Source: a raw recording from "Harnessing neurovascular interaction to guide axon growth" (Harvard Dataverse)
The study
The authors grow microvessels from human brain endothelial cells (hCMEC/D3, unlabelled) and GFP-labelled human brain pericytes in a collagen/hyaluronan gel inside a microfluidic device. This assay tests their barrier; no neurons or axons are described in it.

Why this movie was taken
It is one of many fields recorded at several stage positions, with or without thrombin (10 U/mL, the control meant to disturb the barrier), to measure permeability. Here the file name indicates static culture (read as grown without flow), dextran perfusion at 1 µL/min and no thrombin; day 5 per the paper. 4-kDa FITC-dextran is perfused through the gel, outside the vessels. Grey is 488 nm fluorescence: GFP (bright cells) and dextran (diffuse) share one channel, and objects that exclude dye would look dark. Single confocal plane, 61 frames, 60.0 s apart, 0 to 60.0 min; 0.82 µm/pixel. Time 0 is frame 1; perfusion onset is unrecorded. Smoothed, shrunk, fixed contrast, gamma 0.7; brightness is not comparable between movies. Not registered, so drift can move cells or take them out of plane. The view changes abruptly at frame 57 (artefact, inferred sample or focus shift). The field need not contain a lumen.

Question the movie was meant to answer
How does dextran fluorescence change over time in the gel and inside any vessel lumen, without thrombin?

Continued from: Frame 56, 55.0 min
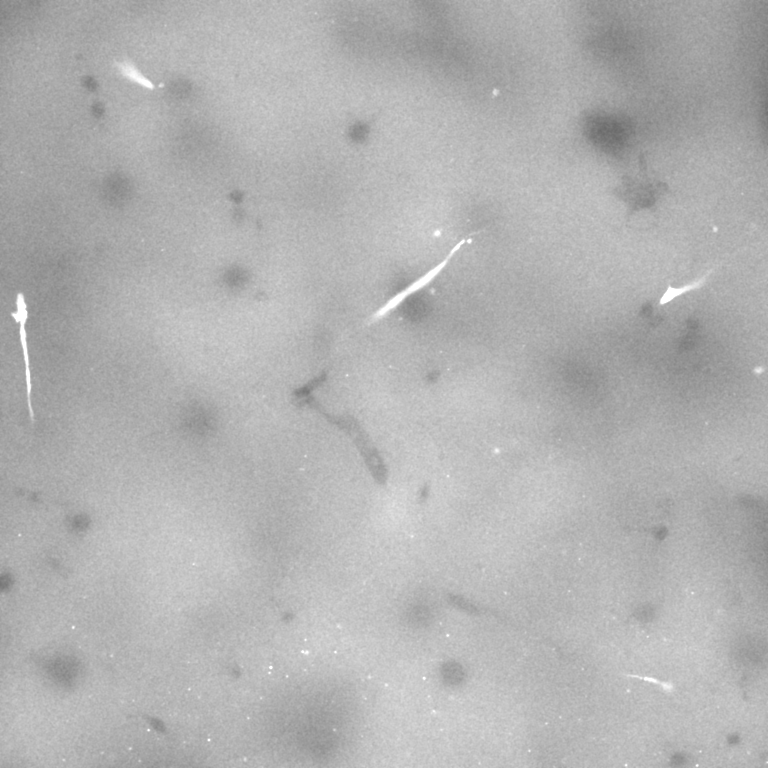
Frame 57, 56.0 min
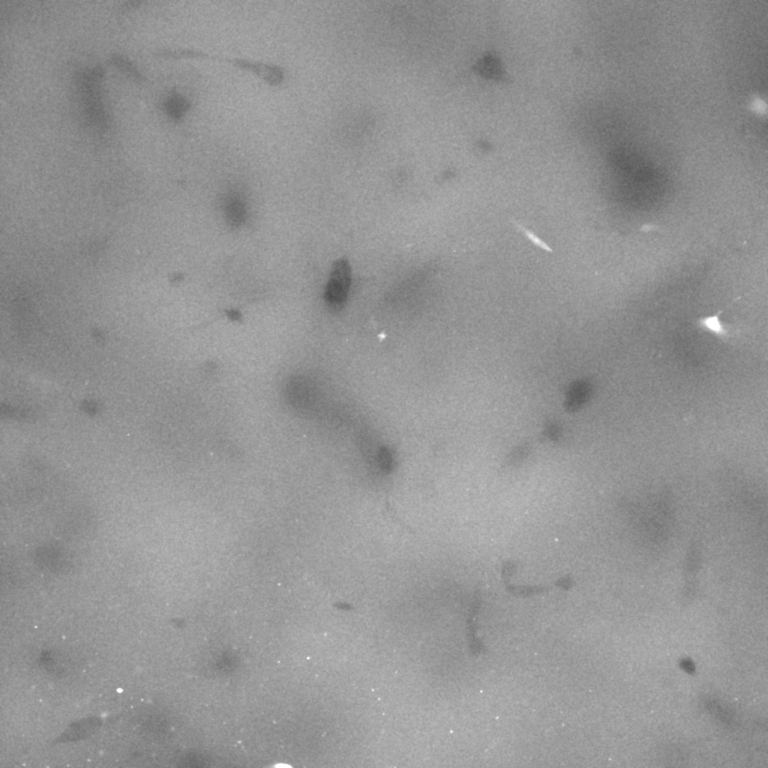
The gel and its cells probably did not change in this minute; a different layer has come into view. The central, left-margin and lower-right pericytes vanish together as unfamiliar cells appear, far too fast for migration or death. A blurred strand lies where the kinked strand was, and a pericyte sits near the former right-hand one. Another position in the same device changes view in the same minute while its gel edge stays almost in place, so a shared focus shift is the likely cause, with little sideways movement. The haze drops by about a quarter with the new view and therefore cannot be read as dextran leaving the gel; the loading curve should stop at 55 min. The upper-right edge is just as dim in this layer, so uneven illumination may account for part of that lasting dimness.

This view shows more elongated dye-poor bodies: a long curved process ending in a rounded body at upper left, and short bent strands in the lower half. They are probably endothelial cells, or weakly labelled pericytes, extending through matrix or linking into early cords. The mottled oval cell near the centre excludes dextran. No wall-bounded lumen is resolved, so junctional sealing remains untested. Particles are again concentrated toward the bottom, consistent with trapping through more than one depth.

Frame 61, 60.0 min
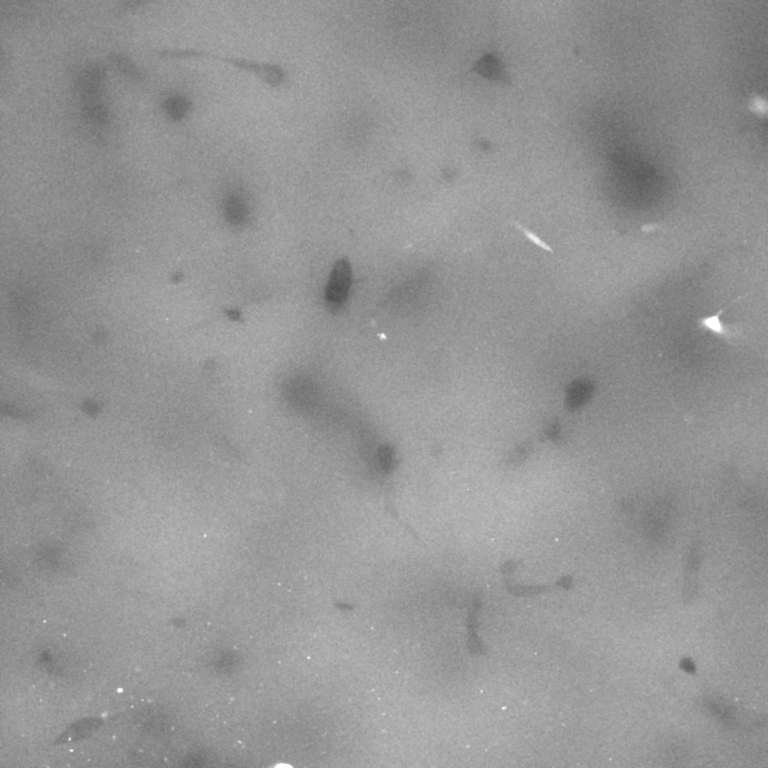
The gel holds a near-constant dextran load over these last four minutes. The haze stays at its new level, so the drop at 56 min came with the change of view rather than from continuing dye loss. Many particles in the lower gel stay put, as if trapped in the matrix. The mobile ones mostly step away from the dye-entry side; a speck in the left-hand gel at 59 min probably lies about 20 µm further along at 60 min. Slow interstitial flow therefore also runs through this layer.

The pericytes and dark cells keep their positions, with no migration or cord remodelling visible. The mottled oval cell looks more evenly dark, and the fine process below the blurred strand is slightly clearer, which slight refocusing could explain. The oval cell's continued darkness fits an intact membrane excluding dye.

Overall, dextran loaded the gel fastest in a burst at 3–5 min, kept rising until about 40 min, then reached a plateau. No wall-bounded lumen was ever resolved, so this field shows matrix loading and cellular exclusion, and leaves endothelial junctional sealing untested.

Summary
Dextran enters this cell-seeded gel around the cells, while intact membranes probably keep it out of cytoplasm. An endothelial tube would add a junctional barrier. The gel loads from the lower left toward the upper right, with a burst from 2 to 5 min. During that burst the soft matrix is pushed up to about 6 µm sideways, and it springs back at 6 min as loading slows. Another position in the same device does the same in the same minutes, so a flow or pressure pulse probably drove dye in. The haze then keeps rising, by about 15% from 16 to 24 min and 11% from 24 to 32 min, and reaches a plateau only after about 40 min. Drifting particles, tracked mostly after 30 min, show slow directed flow through the gel.

Dye-poor cells emerge as a negative stain, including a kinked strand below the central pericyte and a spread cell at upper right. A weakly GFP-labelled cell near the lower-right pericyte turns from bright to dark as dye rises, so darkness does not identify endothelium. Pericyte bodies stay in place, and dim tips fade mainly between 20 and 32 min. At 56 min the view changes, so the 56–60 min frames cannot extend the loading curve.

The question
The movie answers this partly. Without thrombin, extracellular dextran rises about sixfold in the displayed signal by 5 min, when it is near half its plateau, reaches roughly 85% at 24 min and levels off by about 40–48 min. The upper-right margin remains lowest, though uneven illumination may contribute. The drop after 55 min belongs to the view change.

The lumen half is unanswered: no frame resolves a dye-poor interior enclosed by continuous walls. Another field of this device does show a paler interior between dark walls, so such a structure could have been seen had it lain in this plane. The kinked strand is a cell or cord, and its pale areas do not demonstrate filling. Persistent dark bodies support cellular exclusion, but neither an intact nor a leaky endothelial junction can be inferred, and no permeability can be calculated.

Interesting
1. Weakly labelled pericytes may hide among the dark cells. The faint cell beside the lower-right pericyte is 1.8 times as bright as the gel at 0 min, matches it at about 4 min and is about 0.83 times as bright by 40 min; a right-margin cell seems to do the same. Dim processes could also vanish when GFP matches the haze, mimicking retraction. I am confident about the reversal, less about retraction. Red dextran and an endothelial marker would test both.

2. Mobile particles step away from the dye-entry side in successive frames about three times as often as back toward it, typically 15–25 µm per minute, while others lodge in the lower gel. This suggests interstitial flow of roughly 0.3–0.4 µm/s, within the physiological range (PMC7617951) and comparable in strength to diffusion of this dextran across the field (PMC3842966). The direction is clear; particle identity and exact fluid speed are not. Inert beads, faster imaging and reversed perfusion would test this.

3. A dark, rounded body stays against the central pericyte from 0 to 55 min, and another is visible opposite it by 9 min. This could be pericyte–endothelial contact or overlap in depth. Proximity is clear; contact is uncertain. Confocal stacks with CD31 and basement-membrane staining would distinguish them.

